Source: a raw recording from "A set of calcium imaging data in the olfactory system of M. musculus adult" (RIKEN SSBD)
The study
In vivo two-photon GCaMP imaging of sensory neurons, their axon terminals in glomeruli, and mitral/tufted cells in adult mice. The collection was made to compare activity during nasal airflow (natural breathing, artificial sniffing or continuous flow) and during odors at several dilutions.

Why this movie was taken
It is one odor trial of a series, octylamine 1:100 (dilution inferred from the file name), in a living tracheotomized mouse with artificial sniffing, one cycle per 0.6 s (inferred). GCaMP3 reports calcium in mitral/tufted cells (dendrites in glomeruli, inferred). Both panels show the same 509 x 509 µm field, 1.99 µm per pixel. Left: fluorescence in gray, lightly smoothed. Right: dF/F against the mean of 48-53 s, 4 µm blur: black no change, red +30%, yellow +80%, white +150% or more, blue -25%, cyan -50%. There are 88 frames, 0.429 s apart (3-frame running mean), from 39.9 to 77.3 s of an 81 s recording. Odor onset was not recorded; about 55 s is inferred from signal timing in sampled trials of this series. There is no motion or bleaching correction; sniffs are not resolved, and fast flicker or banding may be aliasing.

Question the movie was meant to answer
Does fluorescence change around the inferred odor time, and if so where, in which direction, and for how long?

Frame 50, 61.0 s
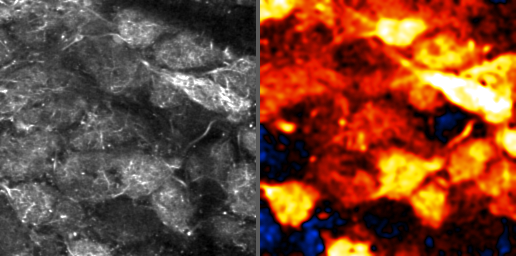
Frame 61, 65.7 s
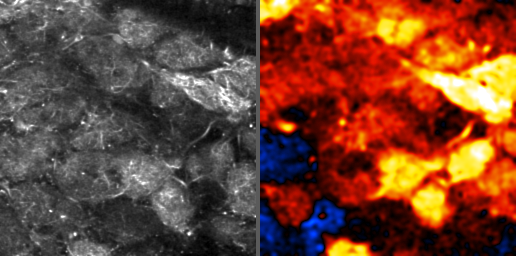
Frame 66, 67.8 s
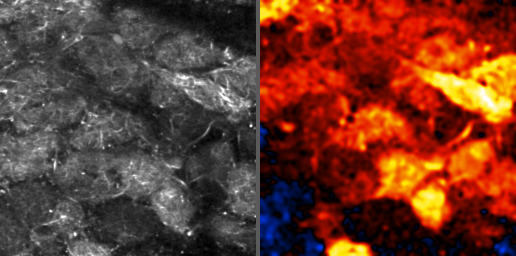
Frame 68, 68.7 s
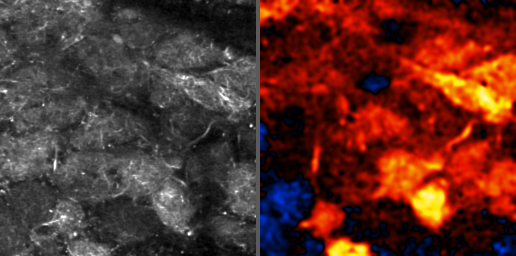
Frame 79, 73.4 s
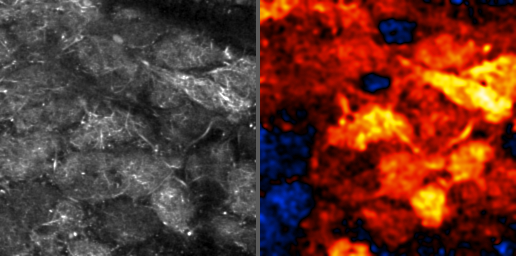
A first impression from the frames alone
Fading during the odor seems to predict suppression afterwards. The lower-left, top and upper right-margin glomeruli are all strongly excited by 56-58 s and all lose much of that signal before the inferred offset. The first two later sit about 10% below baseline. A dim negative patch also appears at the upper right-margin site around 73-76 s, a brief undershoot the notes reduce to a return to baseline. Glomeruli that hold or build during odor stay raised. One slow process, such as receptor desensitization reducing ongoing airflow drive, or cumulative presynaptic inhibition, could cause both the fading and the undershoot.

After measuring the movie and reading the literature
Fading during odor weakly predicts dimming afterwards
In three repeats of one odor trial in one mouse, brain input units that brighten and then fade during the odor tend to end lower afterwards, but only about a third of the fading ones drop below rest, and a few units drop without brightening, so the cause is not settled.

The tests that would settle this, changing odor duration and imaging sensory terminals in parallel, cannot be run on these movies. What follows concerns one field in one mouse, three octylamine trials, and cause is untested.

The described signals are real. In the main movie the lower-left glomerulus rises to +185%, falls to +30% before offset and then sits at -17%. The right margin goes +305%, +127%, -6%, and the top +208%, +135%, -11%. Position is stable and clipping slight. Lower-left dips in three of three trials under either baseline. The right-margin dip is marginal: it fails with the 48-53 s baseline in trials 8 and 9. Top dips in trials 8 and 9 but rebounds first in trial 7.

The predicted relation also exists. Measuring fade from each unit's own peak, excited glomeruli that fade more end lower (rho -0.62, -0.52, -0.73; n=18, 17, 17). The late-odor level predicts the after-level too, so part of this is simply sustained drive carrying over. But fade keeps a partial link with late level held fixed (regions -0.37, -0.35, -0.39, one of three intervals touching zero), and without the three chosen examples it is -0.58, -0.37 and -0.67, significant in two trials of three. An earlier measure using a fixed early window had understated this, and I correct it.

As a rule for suppression it is incomplete. Of 29 ROI-trials that faded by over 30%, 10 dip below rest and 15 stay above +10%. Of 23 excited ones that did not fade, 1 dips. Of 11 unexcited, 4 dip. So among excited units fading is nearly always present when a dip follows, but usually no dip follows, and units that were never excited can dip as well. The one exception, a patch at (116,83), dips in trial 8 after fading by only 13%. Trial-to-trial changes give mixed signs: -0.33 and -0.28 against trial 7, but +0.22 between trials 8 and 9. In lower-left the fade takes 4-5 s while the dip stays flat for about 8 s, so a single time constant does not fit, though slow recovery could.

My reading, inferred, is a mixture: reproducible response types with carry-over, plus loss of ongoing drive that own-input adaptation may contribute to but need not cause. Nose and bulb cannot be separated.

The nearest paper opened, PMC8059884, already describes adapting, suppressed and biphasic glomerular responses and proposes reduced sensory drive. What is left is the fade-to-after correlation in one field, which I did not find in print; the probable source paper could not be opened.

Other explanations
1. One slow cumulative process in the same glomerulus (receptor desensitization, presynaptic inhibition) gives both fade and dip: about 30%.
FOR: 10 of 11 dips among excited ROI-trials are faders; the correlation survives late level and mostly survives dropping the named three. Trial-to-trial, more fading goes with a lower after-level for 7 vs 8 and 7 vs 9 (regions -0.33, -0.28).
AGAINST: 19 of 29 faders do not dip; 8 vs 9 has the opposite sign (+0.22); patch (116,83) dips in trial 8 with fade only 0.13; the corner dips in all three trials without excitation, which needs another route; lower-left fades over 4-5 s but its dip is flat for about 8 s, so one time constant does not fit. The same process with slow recovery is not excluded.

2. Local lateral inhibition: about 15%.
FOR: the largest negative patch spans the lower-left glomerulus and corner, with negative patches beside it; own and neighbour after-levels correlate 0.60-0.66.
AGAINST: shared glomeruli and out-of-focus light also give this; (116,83) and right margin dip beside raised glomeruli.

3. Artefact or processing: about 5%.
The movie is a single plane with a 3-frame running mean (about 1.3 s), display gamma, clipping and no offset subtraction. Averaging cannot make dips lasting seconds, and gamma cannot change their sign relative to baseline. Baseline choice can alter weak ones: lower-left rest drifts down about 7% in trial 8, and right margin fails under the 48-53 s baseline in trials 8 and 9. The excerpt ends at 77.3 s, so recovery is unseen.

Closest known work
Nearest opened: PMC8059884 (passages read). Glutamate imaging on mitral/tufted dendrites finds adapting, facilitating, suppressed (7.2% of glomerulus-odor pairs) and biphasic (3.5%) responses, and proposes OSN adaptation, receptor inhibition or loss of external tufted drive for suppression. Same: response types and candidate causes. Differs: odors of 2-4 s; passages read do not relate fading to a post-odor dip. Left as new: only the within-field correlation of fade with post-odor calcium, in one field.

PMC4585128 (passages read): 30 s odor in GCaMP2 mice reduces later glomerular responses for minutes, attributed to the periphery. Differs: probes a later odor pulse, not resting signal.

PMC8474650 (passages read): mitral/tufted output adapts while sensory input is relatively stable. Differs: repeated pulses.

PMC3610170 (passages read): habituating glomerular responses in GCaMP2 mice; no undershoot relation in passages read.

PMC4672005 (passages returned do not address post-odor dips).

PMC5719977 (opened, no match for offset or below baseline; abstract: mitral cells adapt to continuous odor).

Inagaki 2020 Cell Rep: not opened, seen only as a citation.

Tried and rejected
- My first draft called patch (116,83) a dip without fading. Its signal peaks mid-odor (about 62 s in trial 7), so an early-to-late measure missed the loss. By peak it fades 0.58, 0.13, 0.43, so it is a counterexample in trial 8 only.
- The first fade measure (fixed early window) understated the link: ROI rho -0.43, -0.39, -0.70, and -0.39, -0.08, -0.62 without the named three. Peak-based values replace it.
- The draft said late level explains most of it. In the early-window regressions fade adds little R2 (0.28 to 0.29, 0.49 to 0.52, 0.55 to 0.64), but peak-based partials do not support that as a full account. Adding neighbours lowers the early-window partial to -0.19, -0.20, -0.34; not rerun with peak-based fade.
- Clipping (at most 3.4% of lower-left pixels, 0.6% top, 0 right margin), drift and repeated frames: rejected.
- Baseline fluctuation as a stand-in for ongoing drive: no relation (0.22, -0.05, -0.02); weak test, sniffs unresolved.
- Dip carried into next trial as lower rest: lower-left rest rises 186, 207, 215 over trials 7-9; trial spacing unknown.
- Limits: thresholds (30%, -0.05) set after seeing data; regions not independent; fade shares the late level; multiple tests uncorrected.

